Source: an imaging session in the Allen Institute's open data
# A motor cortex neuron that bursts once the spout it drives is already on its way

For half an hour, one neuron in the motor cortex of a thirsty mouse controlled a water spout. The brighter its calcium signal, the faster the spout approached. The mouse won water on 161 of 176 trials, and until the last few it kept winning while the spout was made almost three times harder to move. That looks like a neuron being trained.

The cells suggest something else. The neuron was nearly quiet for the first seconds of most trials, while its resting glow was enough to make the spout creep forward. Once the spout was well on its way, the neuron burst, together with most of its recorded neighbours, and the mouse began to lick. The burst finished the journey, but it peaked after the water had come, and it grew little over the session. It belonged to a pattern that the circuit already produced before the task began. In the task, that pattern marked the start of drinking and then faded while the tongue was still working.

## The circuit and the task

Layer 2/3 of motor cortex combines sensory and thalamic input with local recurrent activity and passes the result to deeper layers, which reach the brainstem and spinal cord. A brain-computer interface gives one of these cells, the conditioned neuron, an artificial consequence of its own. In published work on this task, mice raised that neuron's activity about 2.2-fold within 40 trials, while most surrounding cells changed little (Daie et al., 2026, bioRxiv preprint).

Here, 36 hand-picked cells were imaged 58 times a second, 150 µm deep in the primary motor cortex of a 16-week-old male mouse. The animal carried a Cas9 gene-editing transgene, but the records name no edited gene, calcium indicator or labelled cell type. They do not give its previous training either. The cells may therefore be excitatory, inhibitory or both.

After 104 seconds of recording with no task came 32 minutes of trials. Each trial began with a sound cue and the spout withdrawn by 7 mm. The spout advanced in proportion to the conditioned neuron's brightness above a fixed threshold. If it arrived within 10 seconds, a lick released water. After a reward, the next trial could not start until the neuron had quietened.

Signals below are percentage changes in fluorescence. A "burst" is a rise to more than 35% above rest lasting at least 0.2 seconds, timed from the foot of the rise; single spikes are not resolved. All measurements come from this one session, and timings rest on the 149 rewarded trials with unbroken recordings.

## 1. The conditioned neuron bursts when the spout is already coming

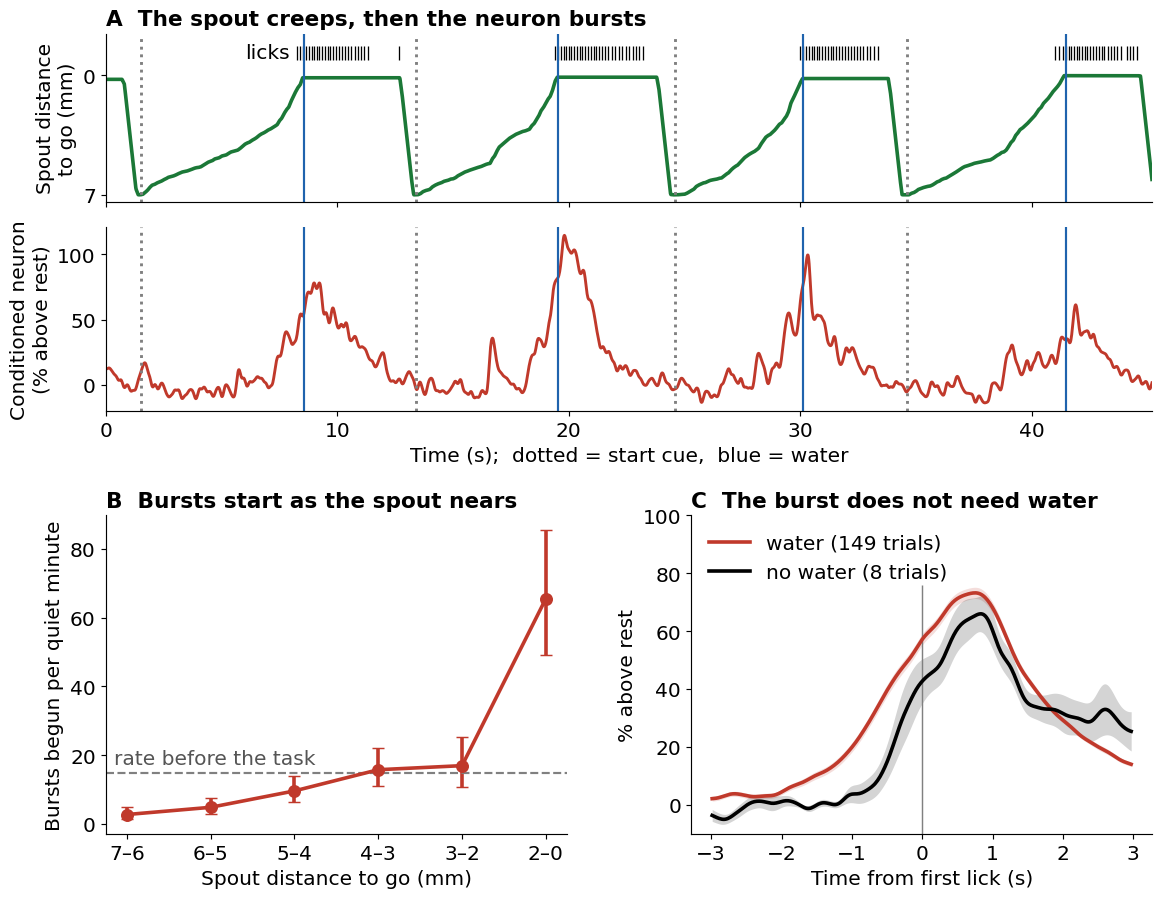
*Four consecutive trials (A), the rate at which bursts begin at each spout distance (B, with 95% intervals), and the burst with and without water (C).*

The neuron's resting brightness lay above the threshold, so the spout moved even when the cell was quiet, at about 0.6 mm per second. At that pace the trip takes roughly 11 seconds, slightly longer than the time allowed. Creep typically covered the first half of the distance, and a burst the rest.

The first burst of a trial began a median of 5.0 seconds after the cue, with 3.3 mm still to go. While the spout was more than 5 mm away, about 4 bursts began per minute of quiet. Within the last 2 mm, the rate was about 65. Before the task, it had been 15. The cell thus burst less often at the start of a trial, when activity would have saved the most time, than when activity earned nothing.

Some link between distance and bursting is built in, because the cell moves the spout and trials start when it is quiet. Elapsed time and the cell's own recent activity would alone produce a ninefold difference between near and far, against the 17-fold difference observed. Distance predicted burst onset better than time did, but added only marginally to time and recent activity together. Bursts also came only slightly earlier when the spout crept faster (rank correlation −0.16). The lateness is clear, but its cause is not settled.

One possible mechanism is a positive feedback loop that runs through the animal. The mouse senses the spout approaching and gets ready to drink. That recruits the neuron, which speeds up the spout. In the published version of the task, a pole on the spout lets the whiskers track its position, and touch is a plausible route here too.

## 2. The burst accompanies the start of drinking, with or without water

A burst was under way at 148 of the 149 rewards, and 171 of the task's 185 bursts overlapped with licking. Much of that is guaranteed, since a burst brings the spout within reach, but the burst's shape is not. It began a median of 0.9 seconds before the tongue first touched the spout and peaked, at 74% above rest, half a second after the water. About two-thirds of the signal came after delivery, when it could no longer earn anything, although the slow decay of calcium inflates that share.

Water was not needed. On eight failed trials the mouse licked the dry spout, and the neuron reached a median peak of 75%, against 84% on single rewarded trials. The pattern across the other 35 cells was also much the same with and without water (correlation 0.85).

Nor did a nearby spout seem to be enough. On one late trial the spout came all the way to the mouth and the mouse ignored it. The neuron stayed quiet for more than four seconds, then burst just as the mouse finally licked. This is a single trial, but it suggests that the cell follows what the animal does more than where the spout is. That could be opening the jaw, reaching with the tongue or bracing the body. Only tongue contacts were available, so the early part of the burst may accompany movements that went unseen.

## 3. A rising baseline paid for the harder task

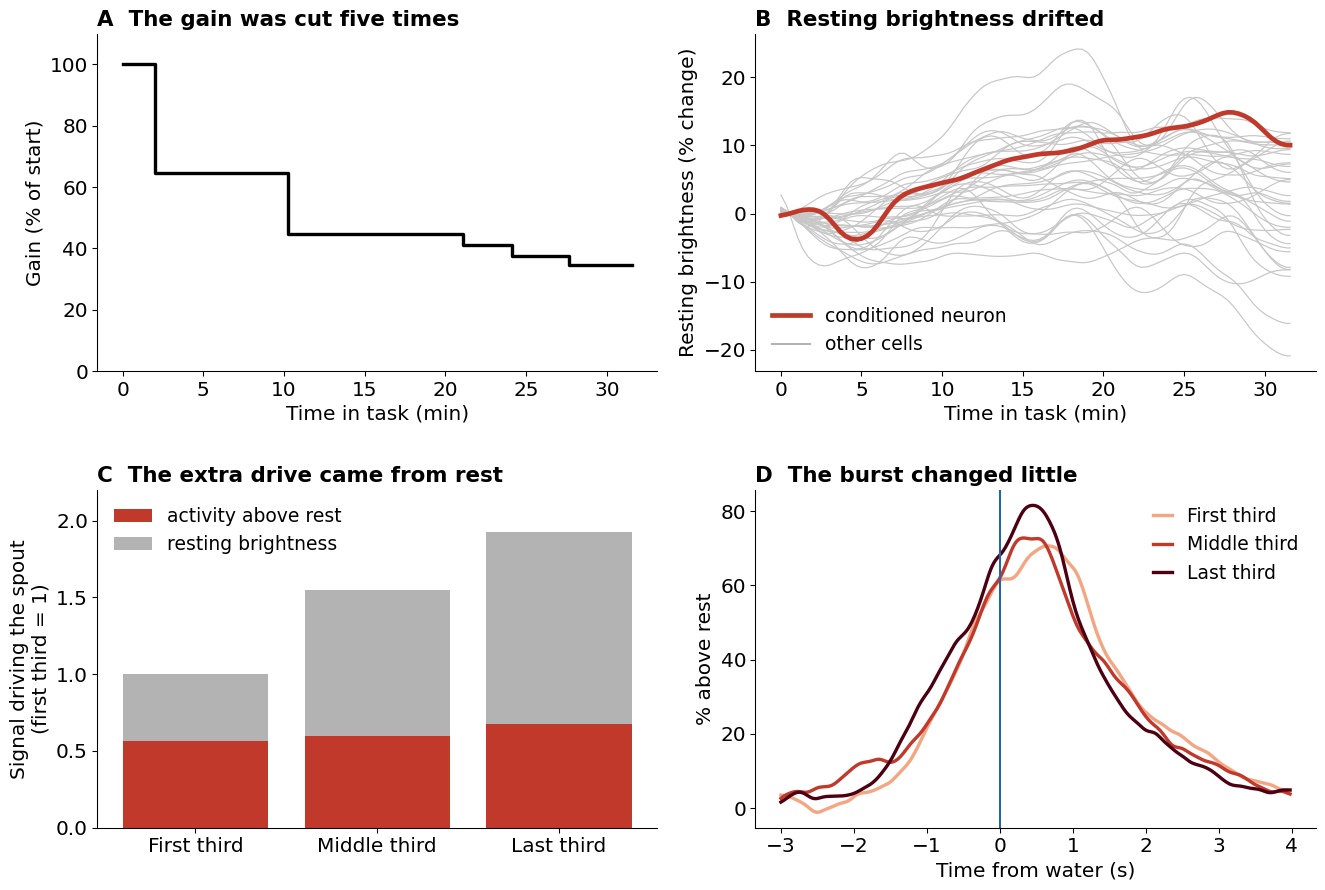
*Spout speed per unit of brightness was reduced (A) while resting brightness rose (B). The bars in C show the conditioned neuron's mean brightness above threshold during trials. D shows its average burst.*

The gain, meaning spout speed per unit of brightness, was cut five times, to 35% of its starting value. The first cut lengthened a successful trial from a median of 3.9 to 5.9 seconds. The next four had little lasting effect: trials took 6.7 seconds in the middle of the session and 5.9 near the end. The mouse succeeded on 160 of the first 169 trials. It then failed six of the last seven, after its drinking bouts had shortened, perhaps because it was sated.

The neuron's mean brightness above threshold nearly doubled between the first and last thirds of the session. However, 88% of that increase came from its resting level. Rest rose by only 12%, but it started so close to the threshold that this almost tripled the margin. The rise and the gain cuts cancelled, and the quiet cell moved the spout at 0.61, 0.63 and 0.65 mm per second in successive thirds.

Activity above rest, averaged over the spout's journey, was 8.0% in the first third and 8.5% in the last (ratio 1.06, 95% interval 0.75 to 1.5). Nor did it grow between the first ten trials and trials 31 to 40, the span of the published doubling (ratio 1.0, interval 0.6 to 1.7).

Why the baseline rose is unknown. Part of the rise was shared and may be optical: between those thirds, 32 of the 36 cells brightened, by a median of 5% across the whole group. Two observations leave room for some learning. The conditioned neuron's baseline rose more than any other cell's, and a gradual increase in steady firing would look much like drift. Its signal in the last second before water also rose from 42% to 48%, and its average peak from 71% to 83%, though neither trend was statistically reliable.

## 4. The neuron is a late member of a local event

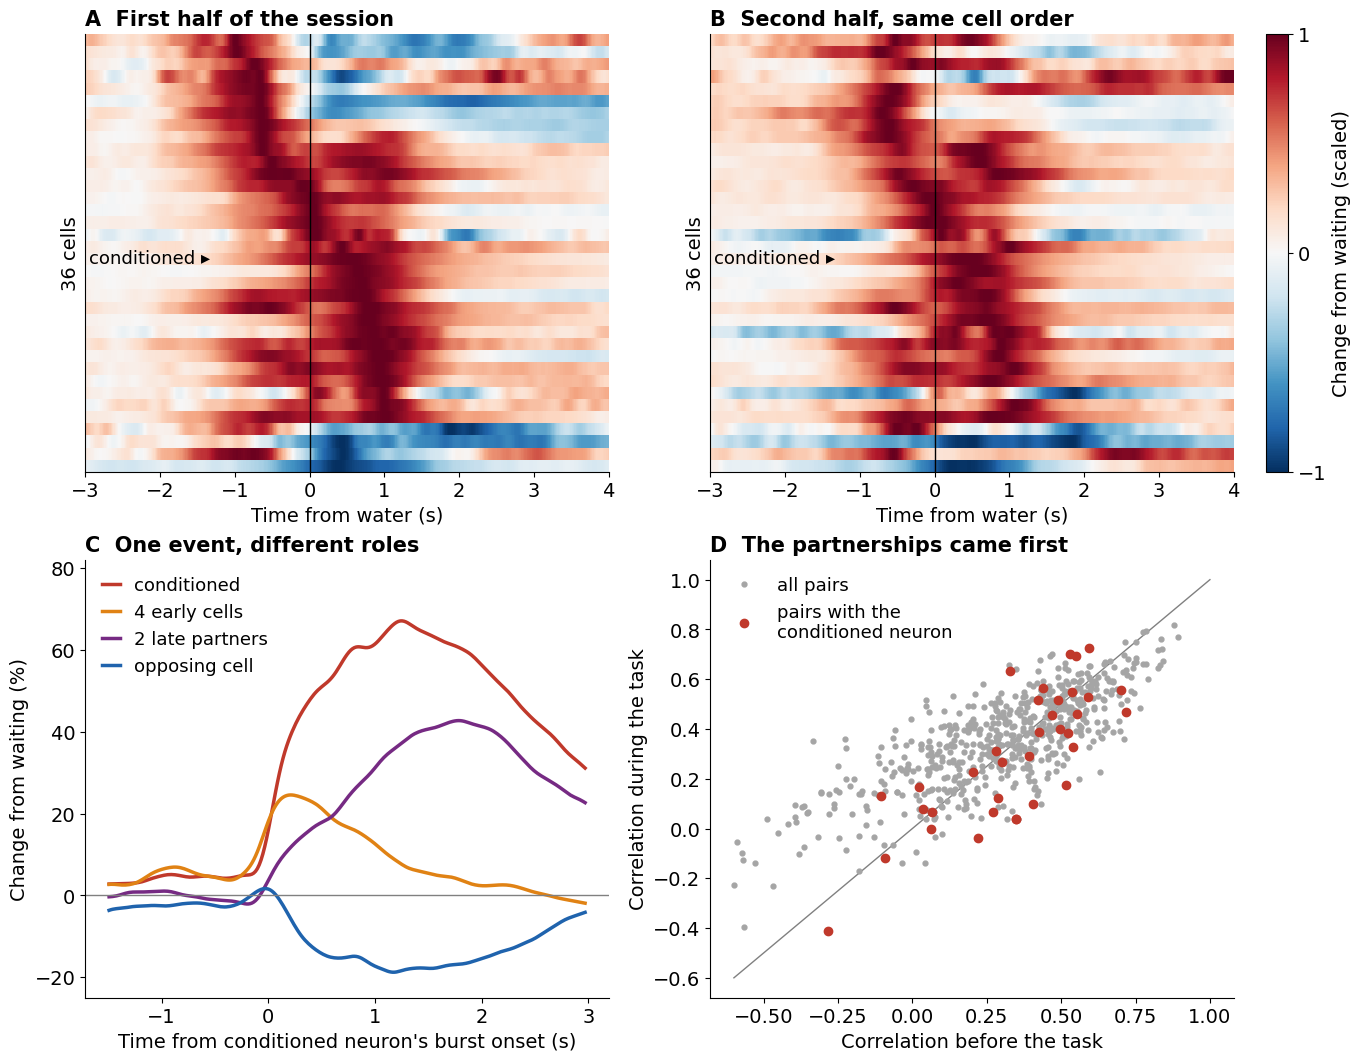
*Each row in A and B is one cell, scaled to its own largest change and ordered by its peak in the first half. "Waiting" is the quiet stretch of a trial before the final approach. C shows selected cells around burst onset. A to C allow for brain movement. Each dot in D is a pair of cells.*

The burst was not private. In the last second before water, 30 of the 36 cells were significantly brighter than during the wait, by a median of 16%. Among the 27 cells whose peaks exceeded 10% after allowing for brain movement, peak times ranged from 0.6 seconds before water to 1.1 seconds after it.

That spread looks like a slow relay, but many cells started together. Of the 27, 23 reached half their peak within one 0.3-second window around the conditioned neuron's burst onset. Shared background light may exaggerate this: discounting the rise seen in even the weakest cells leaves 15 of 24. The cells differed more in how long they went on. The earliest peaked 0.2 seconds into the event and then declined. The conditioned neuron kept climbing for another second. Two of its closest partners rose more slowly still, reaching half their peak after 0.6 and 0.7 seconds. Differences in calcium handling could contribute to these lags.

The start cue picked out the early cells. It evoked a brief response in 20 of the 36, half-risen by 0.12 seconds and peaking at 0.2, though most responses were small enough to be shared background. The four largest, of 8 to 18%, came from cells that were among the first to peak before water. These four also grew more active as the spout neared, before any burst. The conditioned neuron answered the cue with only 3%. That may reflect how it was picked, since the published study deliberately chose active cells with weak cue responses.

A reasonable guess is that the early cells carry a sensory or orienting signal, set off both by the cue and by the approaching spout, while the conditioned neuron and its late partners follow the action that results. A shared input could start them together, but calcium is too slow to distinguish that from rapid spread between cells.

Each cell largely kept its role. Between the two halves of the session, 33 of 36 cells had time courses around reward that correlated above 0.8, with a median of 0.95, against 0.5 between different cells. The order in which cells rose ahead of the water was preserved (rank correlation 0.94). The order of their peaks was less stable (0.53, or 0.76 allowing for brain movement), partly because several cells had two humps.

## 5. The pattern was there before the task

With no cue and no task, the conditioned neuron burst 18 times in 104 seconds. These bursts were briefer than those in the task but not much smaller, with a median peak of 66% against 81%. They recruited the same company: the pattern of rises and falls across the other cells correlated at 0.83 with the pattern during task bursts. What the mouse was doing is unknown, but the brain did not shift as it did during drinking, so the event is probably not specific to drinking.

The match held for the whole group. Across 630 pairs of cells, correlations before the task predicted correlations during it (0.77, whereas shuffled cell identities gave about 0.2 at most). It survived removal of the signal common to all cells (0.79) and allowance for brain movement (0.80), so neither explains it.

This spontaneous activity would have been enough to play the early game. Fed through the spout's rule at the first gain, it completes the trip in a median of 4.3 seconds, against the 3.9 that the mouse achieved. At the second gain it takes 6.0 seconds, against 5.9. At the final gain it arrives in time on only half of attempts, but on 97% if raised to the neuron's late resting brightness.

The task therefore seems to have set the timing of an existing event. Shared inputs and local connections probably fix which cells take part, and the approaching spout may influence when. Monkeys using brain-computer interfaces likewise tend to keep their established patterns of joint activity when the control rule changes (Hennig et al., 2018, eLife). Whether this mouse's pattern came from earlier training is unknown.

## 6. The event ends while the licking goes on

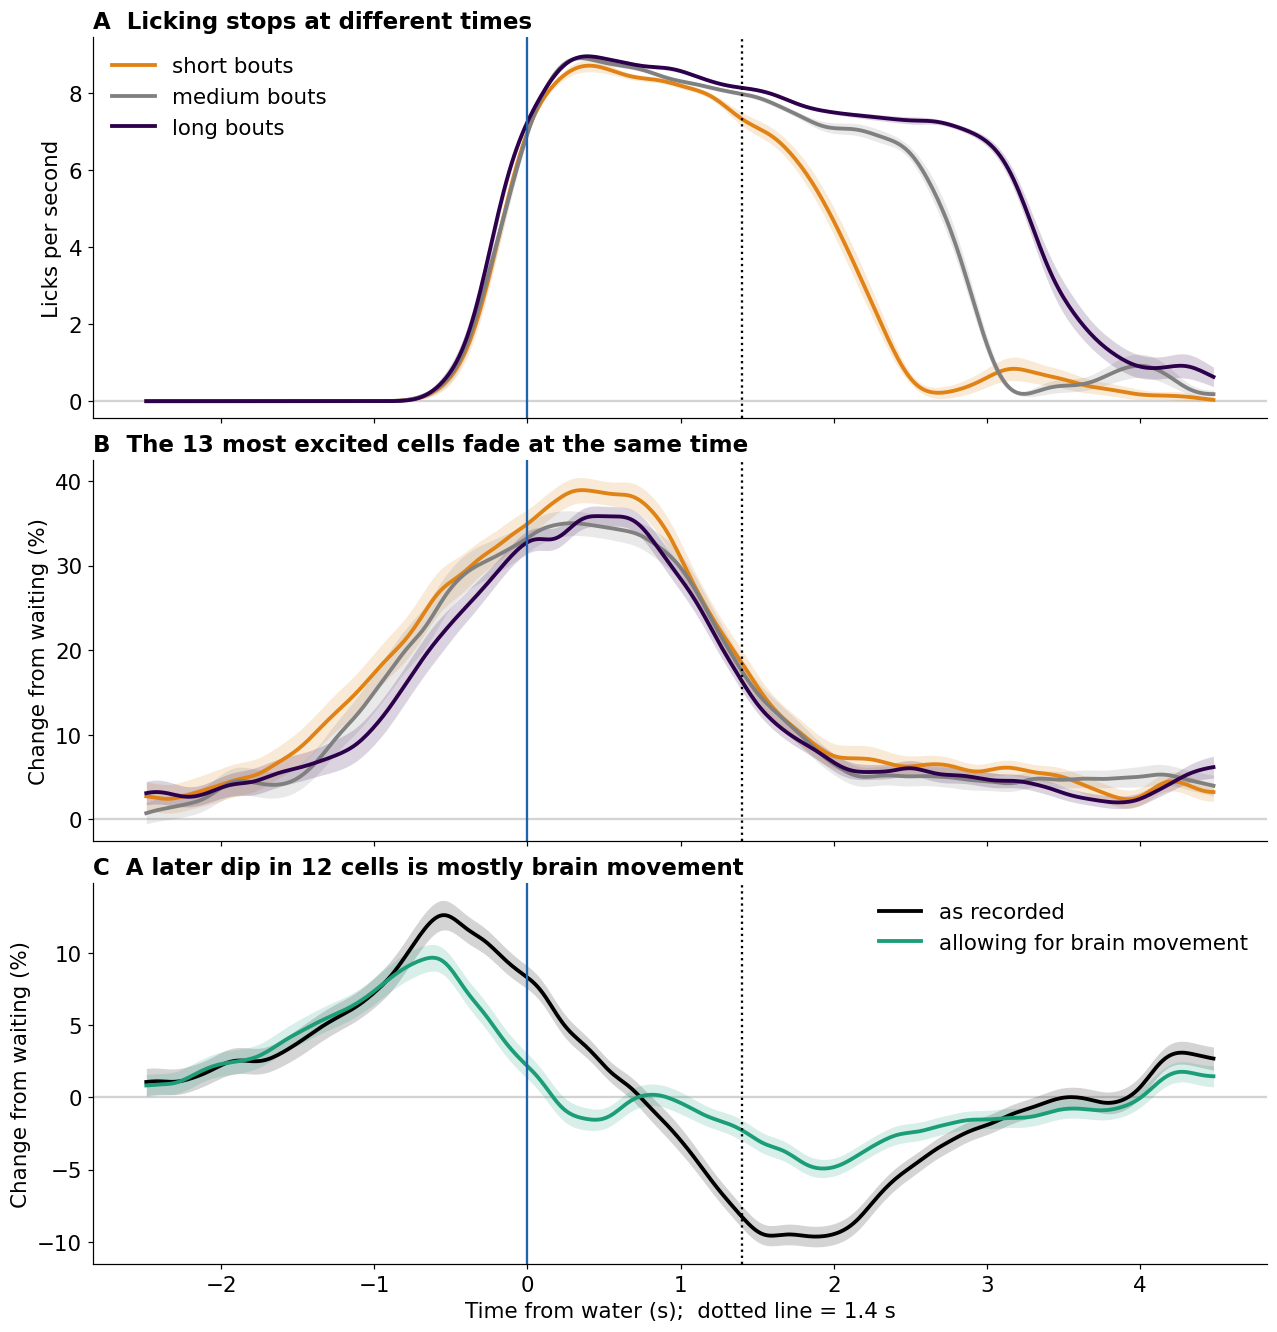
*A and B split rewarded trials into thirds by how long the mouse kept licking; long bouts often ended as the spout withdrew. C pools all of them. Shading shows the standard error.*

If these cells drove each lick, they should stay active as long as the tongue does. They did not. The 13 cells most excited just after water fell to half their peak 1.4 seconds after delivery, or 1.6 allowing for brain movement. That time was the same whether licking ended at 2.1, 2.8 or 3.3 seconds, and across single trials the two were essentially unrelated. In bouts lasting beyond 2.5 seconds, the lick rate eased only from 8.7 to 7.4 per second between the first second and about two seconds after water. Over the same interval, the cells' signal dropped from 34% to 7%. Because calcium lags spiking, firing probably declined earlier still.

The event did not simply run for a fixed duration either. Bursts that began 0.6 seconds before water and those that began 1.6 seconds before it were followed by fading at nearly the same moment, 1.4 and 1.3 seconds after delivery. Reaching the spout, or getting the water, appears to start the countdown. The conditioned neuron was a partial exception to the fixed ending, fading about 0.3 seconds later in long bouts than in short ones.

Other work offers a mechanism. Neurons in a neighbouring premotor area are most strongly modulated at the start of a licking bout (Giordano et al., 2023, Journal of Neuroscience), and steady stimulation of one group of medullary neurons is enough to produce rhythmic lapping (Dempsey et al., 2021, Nature Communications). This patch of cortex may be engaged while the animal positions itself and finds the drop, and then leave the rhythm to the brainstem. The session shows the timing, not that the cells are needed for the movement.

## 7. One cell opposes the burst, but a broader dip is mostly brain movement

One cell behaved as the conditioned neuron's mirror image. It was active during the wait, began to fall as the burst got under way, and was 20% below its waiting level in the first second of drinking. It was the only cell clearly suppressed before the water arrived. Its correlation with the conditioned neuron was −0.42 in the task and already −0.30 beforehand. Local inhibition recruited by the burst could produce this, as could the loss of an input that is present only while the mouse waits.

Between 1.4 and 2.2 seconds after water, about 12 of the 36 cells dimmed, by 9% on average. This resembles a wave of inhibition, but most of it is optical. The brain shifted by roughly 4 µm as drinking began. The microscope followed about a second late, leaving its measuring windows off their cells as the tissue slid back. Allowing for this and for changes in depth leaves a dip of 4%, and on the 26 trials when the windows barely moved it was only 1%. Any widespread suppression was therefore weak. Movement explains only a small part of the opposing cell's fall and about 3% of the conditioned neuron's burst.

## What this says about the system

These cells were chosen by hand, and their signals include light from surrounding fibres, so the fractions above probably overstate how much of layer 2/3 takes part. Arousal and body movement were not measured and may well be part of what drives the event.

Within those limits, the session shows a stable group of motor cortex cells that switches on about a second before drinking, passes from brief responders to sustained ones, and fades about a second and a half after the water. The interface was attached to one of its sustained members. With the spout creeping forward anyway, an event the circuit already produced completed the trip, and the circuit may have had little reason to change. If the approaching spout triggers that event, raising the threshold enough to stop the creep should make the neuron either lose most of its well-timed bursts or learn to start them unprompted.

